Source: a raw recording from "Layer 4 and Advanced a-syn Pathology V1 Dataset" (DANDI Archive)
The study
The authors injected alpha-synuclein preformed fibrils, which seed Lewy-like aggregates, into mouse primary visual cortex (V1) and imaged neuronal calcium there in vivo, in layer 4 at 3-6 months after injection and, in another mouse line, at an advanced stage.

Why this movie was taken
It is one of many runs collected to follow V1 activity. Live Scnn1a-Cre:GCaMP8s mouse 1149, 5 months after injection; the file does not say whether it received fibrils or was a control. Two-photon imaging of GCaMP8s, targeted mainly to layer 4 excitatory neurons; it brightens when they fire and does not label aggregates. The run is labelled DG, read as drifting gratings; stimulus times are not stored. Left: fluorescence. Right: dF/F of the same field against each pixel's 30th percentile in this clip, 0% (black) to +83% (white); fine speckle is noise, embossed edges are tissue motion. An excerpt (raw frames 124-723 of 1500, 10 Hz), 4 frames averaged, so 0.4 s per movie frame; 0-59.6 s. Rigidly aligned and smoothed; bleaching not corrected. Scale not recorded; the view may be rotated or mirrored.

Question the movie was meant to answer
Which labelled cells change in calcium signal during a visual stimulation run, when, and are the changes isolated or shared across the field?

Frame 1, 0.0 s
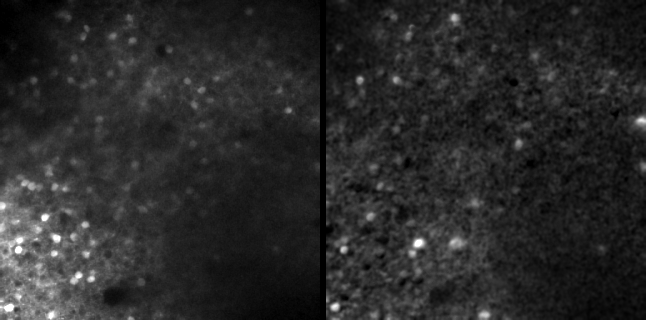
Excitatory neurons of mouse V1, mainly layer 4, report their firing here through GCaMP8s. Thalamic axons carrying retinal signals drive these cells, each spike admits calcium through voltage-gated channels, and the indicator brightens, then fades as calcium is cleared. In mouse V1 generally, cells prefer different grating orientations and directions, so each stimulus should recruit a scattered subset. Alpha-synuclein acts mainly at presynaptic terminals, and seeded aggregates could disturb that drive, but this animal's treatment is unknown and aggregates are unlabelled.

At this moment activity is sparse. Roughly a dozen or two somata stand above their own baseline, strongest in one neuron at the edge of the densely fluorescent patch, with a weaker neighbour touching it. A broader, softer signal nearby is probably a cell slightly out of focus. Many bright somata in that patch show little dF/F, so their brightness probably reflects high expression, resting calcium or better optical access rather than a current burst of firing. Small dark discs in the glowing neuropil are probably unlabelled cell bodies, and the larger dark oval a vessel. The active cells are scattered. The whole field also sits about 16% above its baseline, but the vessel shadow shares this, so it is not evidence of neuropil firing. One frame cannot say whether a grating or spontaneous firing drives the cells.

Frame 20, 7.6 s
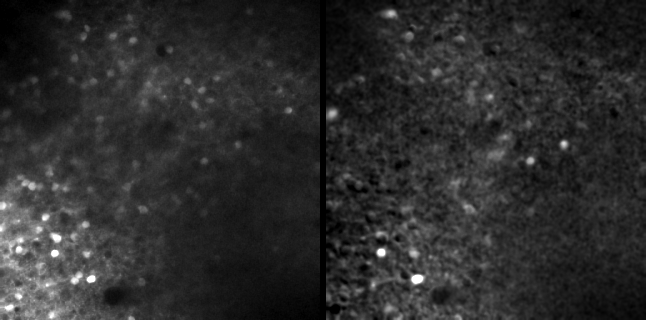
The active population has turned over: the neurons leading at the start have fallen quiet and a different scattered few now carry the strongest calcium signals. The brightest starting cell stays high for about a second and is close to baseline by 2.4 s, as expected once firing slows and calcium is pumped out. In the dimmer tissue, one neuron rises from 2.4 s, peaks near 4.4 s and stays elevated, while two neighbours flash near 3 s and a nearby cell becomes strong only by 6.4 s. In the dense patch, three neurons brighten between about 4 and 7.6 s; one is already fading as the other two climb.

These staggered onsets argue against one synchronous volley. Changing grating drive onto differently tuned cells could produce them, as could spontaneous firing. The whole field also dims by about a fifth from 4.8 to 5.6 s and rebounds by 6.4 s. Tissue and vessel shadow change together, so this may be an optical or focal fluctuation rather than neuropil activity. The embossed edges late in the interval mark tissue motion, so only the compact, sustained somatic rises count as firing.

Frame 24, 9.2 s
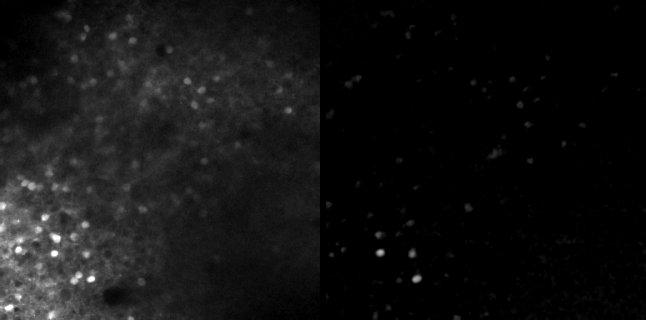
The active set is turning over again, with firing probably slowing in some neurons while others hold their calcium. In the dimmer tissue, the two neurons that were strong at 7.6 s fade by 8.0-8.4 s, while the background is still high, so their decline is probably real calcium clearance. In the dense patch, two leaders stay well above baseline throughout, which suggests continued spiking or slow clearance after a strong burst. Their weaker neighbour climbs until about 8.4 s, then declines.

From 8.4 to 9.2 s the whole field dims by about a fifth, in nearly the same proportion in the dense patch, the dimmer tissue and the vessel shadow. A proportional loss excludes a simple offset or stray light, while the somata keep most of their contrast, so weaker excitation alone does not explain it either. Shared neuropil quieting or a focal change remains possible, and the late dimming of somata is not evidence of population silencing. A few small somata in the dim tissue still stand out at 9.2 s; they may be new recruits, though sharper focus could also reveal them.

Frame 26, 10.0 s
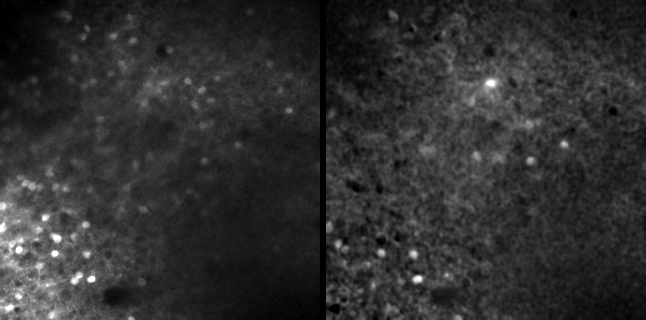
One neuron in the dimmer tissue has probably begun a strong burst. It is quiet at 9.2 s, a soft spot at 9.6 s and the strongest signal there by 10.0 s, far outpacing its surroundings. A rise within about 0.8 s fits calcium accumulating over several spikes, although a focal shift may add to it. Two small somata already visible at 9.2 s also strengthen, but part of that gain is shared with the background.

In the dense patch, the brightest neuron at 9.2 s dips and then barely recovers while the background rises, so its firing has probably slowed. The other leader gains far more than its surroundings, consistent with renewed spiking.

The whole field brightens together by more than a quarter, in similar proportion in tissue and vessel shadow, which excludes a simple detector offset but does not isolate neuropil activity. Tissue also moves: several somata faintly elevated at 9.2 s vanish and others turn dark, so the earlier possible recruits were mostly focus effects. Movement-linked arousal can raise V1 activity, but that is a guess here.

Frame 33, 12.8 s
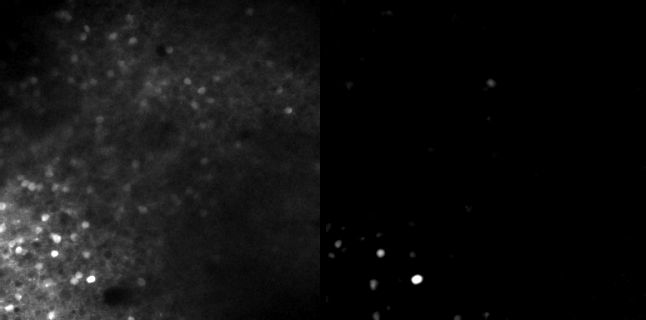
A few neurons are firing in overlapping but separately timed bursts. In the dense patch, one leader stays far above baseline through 12.8 s, even as the background collapses, so it has probably kept spiking for seconds. A second leader surges between 10.4 and 10.8 s and holds to about 12.4 s, as if a renewed burst lasted nearly two seconds; its drop at 12.8 s coincides with the background collapse. A third, weaker cell emerges there from about 10.8 s and persists.

In the dimmer tissue, the neuron that flared at 10.0 s stays elevated and is still visible at 12.8 s, which supports a real burst over a focal shift. A soft neighbour touching it rises and fades by 12.0 s. Below them, a small soma jumps at 11.2 s and is almost gone by 12.8 s, fitting a brief burst followed by calcium clearance.

Such mixed durations could reflect different grating tuning, though stimulus timing is unknown. The field-wide dips, deepest at 12.8 s, still cannot be read as population silencing.

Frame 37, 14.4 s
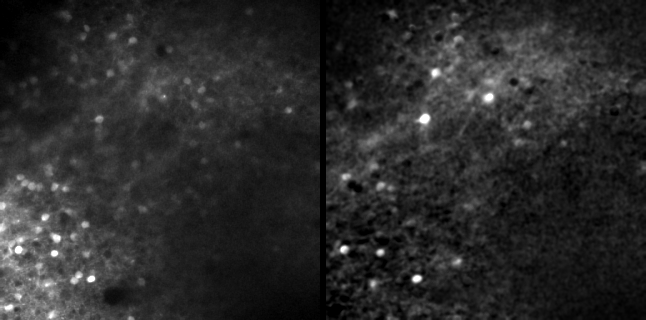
A new group of neurons has begun firing almost together in the dimmer tissue, the most shared recruitment so far. At 13.2 s these cells are quiet; by 14.0 s three separate somata stand out. Two keep climbing to 14.4 s as a fourth surges beside the now faint neuron that flared at 10.0 s, while the third already fades. Calcium is thus building in some cells as it clears from another.

The whole field rebounds at 13.6 s, still compatible with an optical fluctuation. By 14.4 s, however, a band of neuropil around these somata brightens about 10% more than the rest of the field, and a thin process, probably a dendrite, appears below the fourth. That pattern favours local dendritic and axonal activity, though out-of-focus light and motion may contribute. A new grating or a spontaneous network event could recruit them.

In the dense patch, one neuron strengthens from 13.6 s, another rises briefly and then weakens, and the long-lasting leader remains strongly elevated, consistent with continued spiking.

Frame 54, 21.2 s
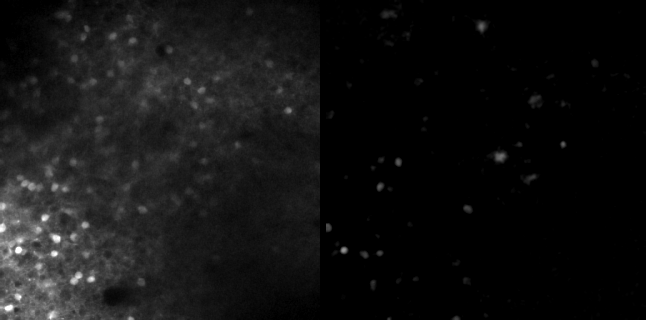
A second group of neurons in the dimmer tissue becomes active as the 14.4 s group winds down. Of that earlier group, one is near baseline by 15.6 s, one dwindles through 17.6 s, and the one with the thin process lasts until about 18.8 s, so spiking probably stopped at different times. About six neighbours stand out at 15.6 s. Several weaken by 17.6-18.8 s, then a similar set returns by 20.0 s. Repeated common drive, from a grating or local recurrent excitation, could do this, but motion shifting the focal plane could also hide and reveal the group together.

Another cell flares at 17.6 s, then spreads into a soft halo as nearby neuropil rises about 10% above the rest of the field at 18.4-18.8 s, suggesting local dendritic and axonal activity, though defocus may contribute. A distant neuron bursts from 17.2 s and stays high until about 20.4 s.

In the dense patch, one neuron stays elevated throughout, while another at its margin peaks near 18.8 s and decays. The field-wide surges at 14.8 and 19.2 s are the strongest so far, but their uniformity, like that of the collapse at 21.2 s, leaves shared activity or silence unproven.

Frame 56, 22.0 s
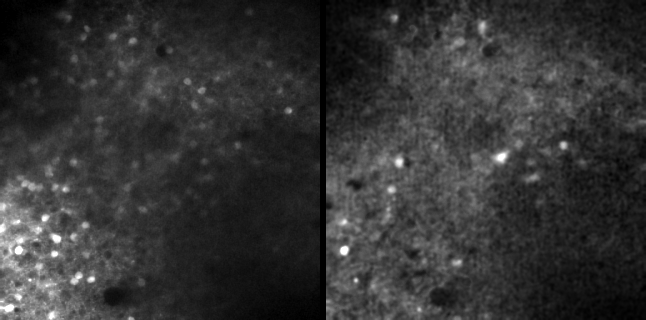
A few neurons keep firing while a diffuse signal brightens the whole field around them. From 21.2 to 22.0 s fluorescence rises by about a third in the dense patch and dimmer tissue, by almost as much in the dimmest areas, and just as much in the vessel shadow. A proportional rise rules out simple stray light or a detector offset. Somatic contrast grows much less, so brighter excitation alone is also a poor fit; shared neuropil calcium, out-of-focus light or a focal change could contribute, but the vessel's equal rise argues against reading it as neuropil firing alone.

In the dimmer tissue, the central neuron intensifies from a soft halo to a compact, strong signal, probably from continued or renewed spiking plus sharper focus. The long-active neuron in the dense patch stays high.

At the patch's upper margin, one soma fades as its neighbour brightens, with a beaded trail beneath that may be a dendrite. Other somata vanish within 0.8 s while vessel outlines change. This probably reflects a focal shift, so neither the swap nor the losses establish firing changes.

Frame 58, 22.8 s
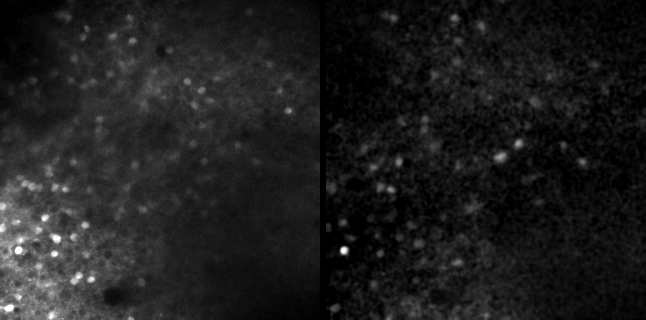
Firing is probably shifting from one neuron to its neighbour in the dimmer tissue. The central cell, strongest there at 22.0 s, declines but remains elevated, while the soma beside it climbs from faint to at least as strong by 22.8 s. Because that neighbour rises as the background falls, spiking is a reasonable explanation. Farther out, one soma fades as another strengthens; different tuning could produce both exchanges, but refocusing could mimic them. The long-active neuron in the dense patch barely changes, consistent with continued firing.

The diffuse rise partly reverses within 0.8 s, falling by about 14% overall and, slightly less, in the vessel shadow. GCaMP8s can decay this quickly, so brief shared neuropil activity remains possible, but so does returning focus. Faint somata reappear as dark motion edges soften, favouring some return of the focal plane. The beaded trail vanishes by 22.4 s while its soma persists, so my dendrite reading now looks weaker than a motion effect.

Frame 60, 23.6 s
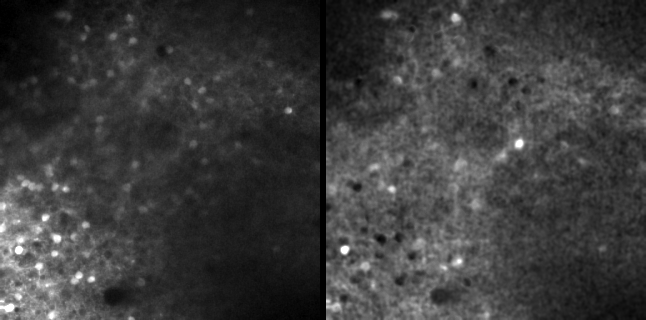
One neuron in the dimmer tissue is probably still firing as its neighbour quiets, extending the exchange seen at 22.8 s. The original central cell shrinks to a faint streak by 23.6 s, while the soma beside it stays high at 23.2 s and then strengthens more than its surroundings. The long-active neuron in the dense patch remains strong, consistent with continued spiking, and a pair of somata near the large vessel also gains signal, less conclusively because the tissue between them brightens too.

The field brightens again by about a fifth, and the vessel shadow and darkest tissue rise by a similar fraction, so this is not confined to labelled neuropil. Many labelled somata do not follow: several, in both the dense patch and the dimmer tissue, become dark discs against it. Brighter excitation alone should lift those cells as well, so that explanation weakens. Shared activity in dendrites and axons while these somata stay quiet remains possible, but a repeated focal shift, carrying somata out of plane, explains the discs more simply. They are not evidence of inhibition.

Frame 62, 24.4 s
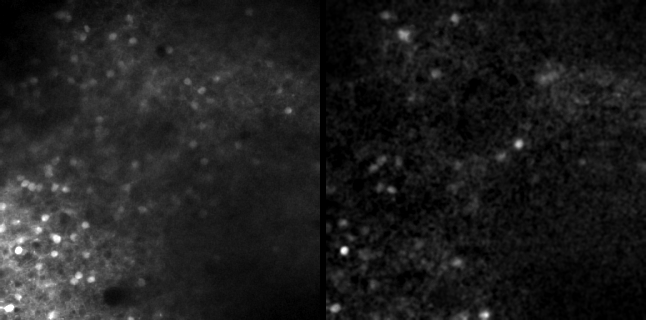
A few neurons keep firing, and a new one has probably joined them, while the diffuse signal around them falls away. In the dimmer tissue, a soma indistinct at 23.6 s stands out by 24.0 s and holds to 24.4 s although the background drops steeply, which fits a fresh burst, perhaps helped by refocusing. A cell at the dense patch's lower margin also strengthens against that fall. The long-active neuron barely changes, so it is probably still spiking. The soma that took over at 22.8 s dims but stays prominent, while its earlier partner sharpens from a streak into a weak spot.

Elsewhere, a soft somatic signal emerges within neuropil that stays raised longer than its surroundings, suggesting local dendritic and axonal activity, though out-of-focus light could contribute.

Several dark discs fade as small neighbouring somata reappear together, supporting a returning focal plane over the release of silenced cells. The wider neuropil drop therefore remains weak evidence of quieting.

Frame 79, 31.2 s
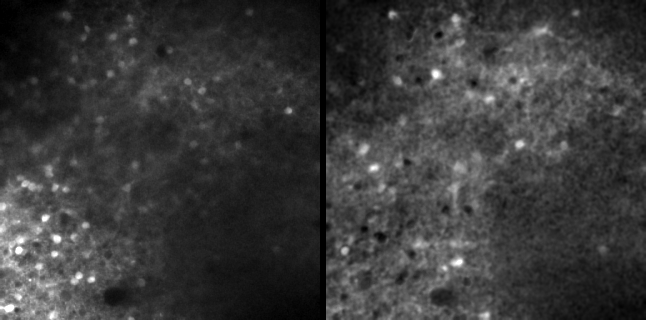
A small group of neurons in the dimmer tissue has been recruited almost together. One soma starts to emerge at 28.8 s, and by 29.2 s it, its adjacent partner and a third cell all stand out, with a fainter distant cell, while the field as a whole is dim. Onsets within about 0.4 s suggest a common drive, from a grating or recurrent excitation. Two of them, the first soma and the third cell, also rose together at 14.0-14.4 s, so part of that set has probably been recruited again. The pair then weakens over the next two seconds while the third cell stays high. The soma that took over at 22.8 s stays prominent throughout, probably still spiking, while the burst that began around 24.0 s fades by about 26 s. The long-active neuron in the dense patch dims from 28.8 s; its firing may be slowing, but dark discs appear around then and persist, so refocusing could contribute.

By 31.2 s the whole field has brightened again, vessel shadow included, to a level already reached in earlier surges, and thin processes, probably dendrites, stand out. Shared dendritic and axonal activity is plausible, but focal drift or a common optical change could add to it. The 25.6 s collapse remains uninterpretable as silencing.

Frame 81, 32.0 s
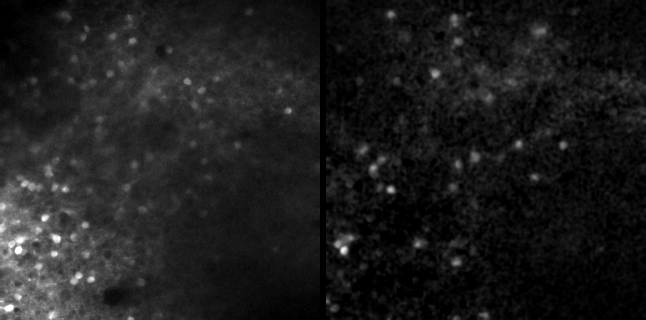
Several neurons have probably just begun firing almost together, in both the dense patch and the dimmer tissue. By 31.6 s, at least two somata stand out in the dimmer tissue, another at the patch's upper margin, and neighbours join an already elevated cell deep in the patch. Most stay above baseline at 32.0 s despite the background collapse, although the two in the dimmer tissue weaken. A new grating or local excitation could recruit them, but the tissue shifts simultaneously, so refocusing may have revealed some. One dark disc becomes a bright soma within glowing neuropil and then fades, too brief to separate firing from motion. The pair beside the large vessel weakens, so its spiking may be slowing.

The neuropil eases by 31.6 s, then collapses within 0.4 s, leaving a faint band in the dimmer tissue. That speed favours an optical or focal contribution. The processes I called dendrites at 31.2 s now look less certain, because one gives way to a rounded soma.

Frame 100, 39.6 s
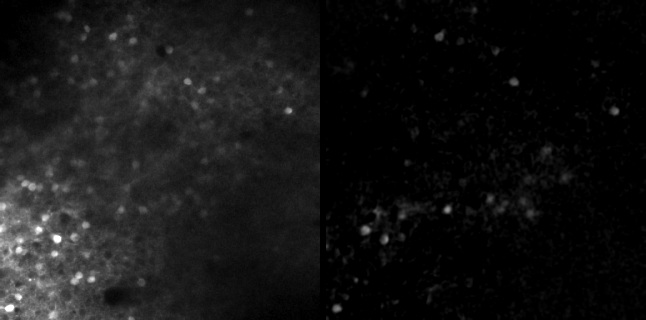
A fresh group of neurons appears along the dense patch's upper margin and into the adjoining dimmer tissue, after the 32.0 s group has largely quieted. At 37.2 s these cells are indistinct. By 38.4 s three or four stand out, and by 39.6 s one at the margin strengthens while the outermost weakens. A newly effective grating or recurrent excitation could drive them, but the fine pattern of inactive tissue also changes abruptly near 37.6 s, so a displaced focal plane probably reveals part of the group. Neuropil around them is only a few percent above the rest, too weak to claim local dendritic activity.

A similar change near 33.6 s accompanies an earlier set. One neuron at the patch's far lower corner becomes strong by 33.6 s, another within the patch and one in the darkest tissue rise with it, and a soma beyond the patch margin follows by 36 s. Several outlast two background collapses and then fade at different rates, which fits seconds of spiking followed by calcium clearance, although their shared onset may be focal. The long-firing cell deep in the patch fades from 34.4 s, so its spiking probably slowed.

The diffuse surge at 33.2 s again brings dark discs, consistent with refocusing; the collapses at 34.4 and 37.2 s hide weaker cells, so they cannot show silencing.

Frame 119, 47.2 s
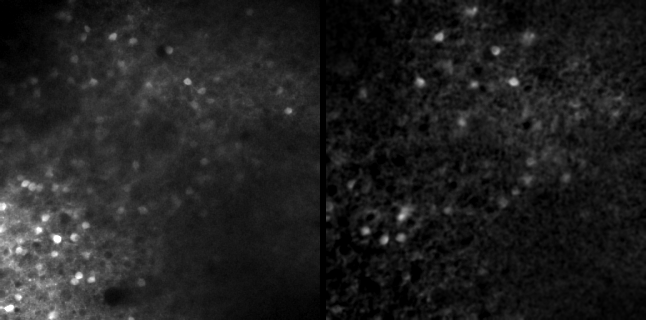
A broad set of neurons is now elevated for several seconds, spreading from the dense patch's upper margin through the dimmer tissue. Four or five neighbouring somata at the margin stand out by 43.2 s, along with about ten elsewhere, far more than the few seen there at first. They persist through the 44.8 s background collapse, so they are not flicker. Persistence does not prove shared firing, however: the inactive tissue has held the shifted pattern it took near 37.6 s, and a displaced plane would show the same cells steadily brighter. Gradual climbs and uneven fading in individual cells still favour some real calcium change.

The isolated cell beside the margin group climbs over several seconds, holds until about 44.8 s and is faint by 47.2 s although the background rises, so its spiking has probably slowed. The neuron at the patch's lower corner is already quiet by 42.0 s.

In the dimmer tissue, two somata emerge by 42.0 s and remain elevated. A neighbour, modestly elevated since 39.6 s, climbs from about 45 s, before the broad rise, which fits a stronger burst. Repeated grating drive could explain this, though spontaneous firing could too.

The field-wide rises at 43.2 and 47.2 s again carry dark discs, so focus may contribute.

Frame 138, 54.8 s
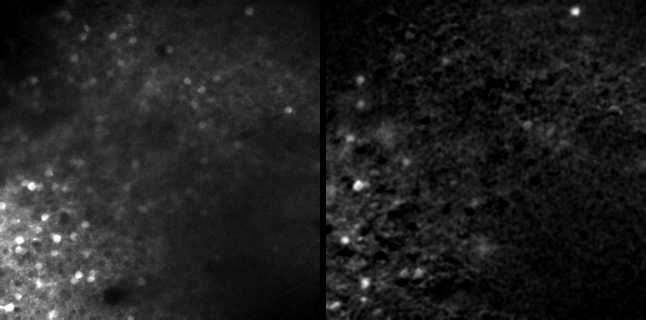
The visible set changes from the upper-margin and dimmer-tissue neurons to others within the dense patch, but this cannot all be read as firing passing between them. One margin cell intensifies by 48.4 s while three neighbours fade, and its burst winds down by 49.6 s; the dimmer-tissue neurons that led at 47.2 s have also quieted. The fine pattern of inactive tissue shifts abruptly near 48.6 s, and two neurons prominent at 34-38 s return together then, so a displaced focal plane probably contributes to the turnover.

At least three patch neurons stand out by 49.6 s. The strongest holds through the deep 51.2 s background collapse and remains bright at 53.6 s, consistent with seconds of sustained spiking, then weakens by 54.8 s. Another near the patch's lower edge persists throughout.

Two adjacent somata emerge together by 52.4 s, but so do two others outside the patch as the tissue shifts again, so refocusing may reveal them. They dim at 53.6 s and only one returns strongly by 54.8 s; that divergence favours a separate burst in that cell. A distant neuron in the dimmer tissue also flares abruptly at 54.8 s. Changing grating drive could explain part of this turnover, as could spontaneous firing.

Near 48.8-49.6 s the patch's neuropil holds up while dim tissue darkens. A falling offset does not explain the patch's brief rise at 48.8 s, but the tissue shift might, so local activity is unproven.

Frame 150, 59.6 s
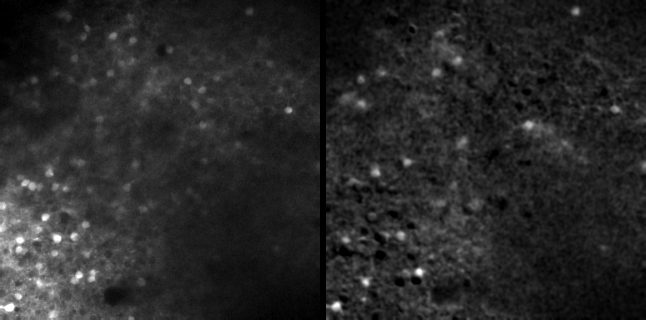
Activity has moved to another scattered set of neurons, mostly in the dimmer tissue. The strongest cell at 54.8 s, in the dense patch's upper margin, fades over about 1.6 s, fitting calcium clearance after a burst ends. The distant neuron that flared then drops by more than half within 0.4 s, flares again at 57.6 s and is rising once more at 59.6 s, which fits repeated short bursts, though motion may modulate it. By 58.0 s a cluster of somata far from the patch and one soma just beyond its margin stand out. Several hold as the background dips at 58.8 s, favouring real firing; a shared grating could recruit them, though spontaneous activity could too. The cluster's arc-shaped edges at 57.6 s show that tissue motion also contributes.

Another neuron sharpens from a diffuse glow by 58.0 s. A band beside it, already visible near 56 s, returns by 59.6 s; it is probably its dendrites or active neighbouring neuropil, though out-of-focus light may contribute.

In the patch, one lower neuron persists through the 57.2 s collapse, consistent with continued spiking. The bright soma near the large vessel now borders dark discs, so displacement may explain its gain. The final field-wide rise also brings dark discs, leaving shared activity unproven.

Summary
In V1, thalamic and recurrent cortical inputs make excitatory neurons spike. Calcium enters with each spike, GCaMP8s brightens, and clearance dims it again. Over this minute, activity passed through changing, scattered sets of neurons, mainly as bursts lasting one to several seconds. The starting set quieted within seconds. One neuron in the dense patch stayed high from about 7 to 16 s, most strongly from 10.8 s, and another from about 14 to 34 s with dips near 25 and 29 s, so sustained spiking is likely. Several neurons in the dimmer tissue rose almost together at 14.0-14.4 s, and a partly overlapping group did so at 29.2 s. Firing probably passed between two neighbours at 22-24 s, and a loosely shared group stood out at 32 s. After about 33 s the sets change with abrupt shifts in the pattern of inactive tissue, near 33.6, 37.6, 48.6 and 52 s. The broad group at 38-48 s, the patch neurons at 49-54 s and the mostly dim-tissue set at 58-59.6 s are therefore partly focal. Field-wide surges and collapses change tissue and vessel shadow in similar proportion, often with dark discs, so they do not reliably report population activity or silence.

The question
The movie answers this partly. Neurons in both the dense patch and the dimmer tissue change, mostly as separately timed bursts. At 12.8 s a few somata, chiefly in the patch, stay high despite the background collapse, the clearest evidence of isolated firing. The best evidence of shared firing is at 29.2 s: several dimmer-tissue cells jump within about 0.4 s, while the field is dim and without a clear tissue step. The group at 14.4 s, with its local neuropil glow, supports it, although tissue also moved then. The group at 38-48 s is less convincing than its persistence suggests, because it appears and disappears with shifts of the tissue. Truly field-wide somatic recruitment is not shown: the broad swings are proportional everywhere, which excludes a simple offset, while somatic contrast changes less, which excludes brighter excitation alone; neuropil activity, out-of-focus light and focus remain mixed. Smaller swings also occur in a spontaneous-activity run from another mouse, so they do not require gratings. Without stimulus times, no burst can be called grating-evoked, and no effect of fibrils can be inferred.

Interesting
First, two dimmer-tissue neurons that rose together at 14.0-14.4 s rose together again at 29.2 s, with weaker partners common to both. They could belong to a recurring ensemble, through common tuning or recurrent excitation. Confidence is low to moderate: two events about 15 s apart could be chance, and motion accompanied the first. The resemblance between 22.8 and 32.0 s is weaker evidence, because the frames near 28 s match as well. Repeated gratings, blank periods and multi-plane imaging would test this.

Second, individual patch neurons hold calcium for many seconds, one for about twenty. This could mean sustained drive, heightened excitability or slow calcium clearance. I am fairly confident of the elevation, but not of its cause. Targeted electrical recording with imaging would separate firing from clearance; comparing fibril and control mice, with aggregate labelling afterwards, would test for pathology.

Third, neuropil around active somata at 14.4 and 18.4-18.8 s rises about 10% above the rest of the field and could be local dendritic and axonal activity; strong neuropil signals are known for jGCaMP8 indicators (PMC10060165). Confidence is low to moderate, given motion and out-of-focus light. A calcium-insensitive structural marker, or soma-targeted GCaMP, would test this.

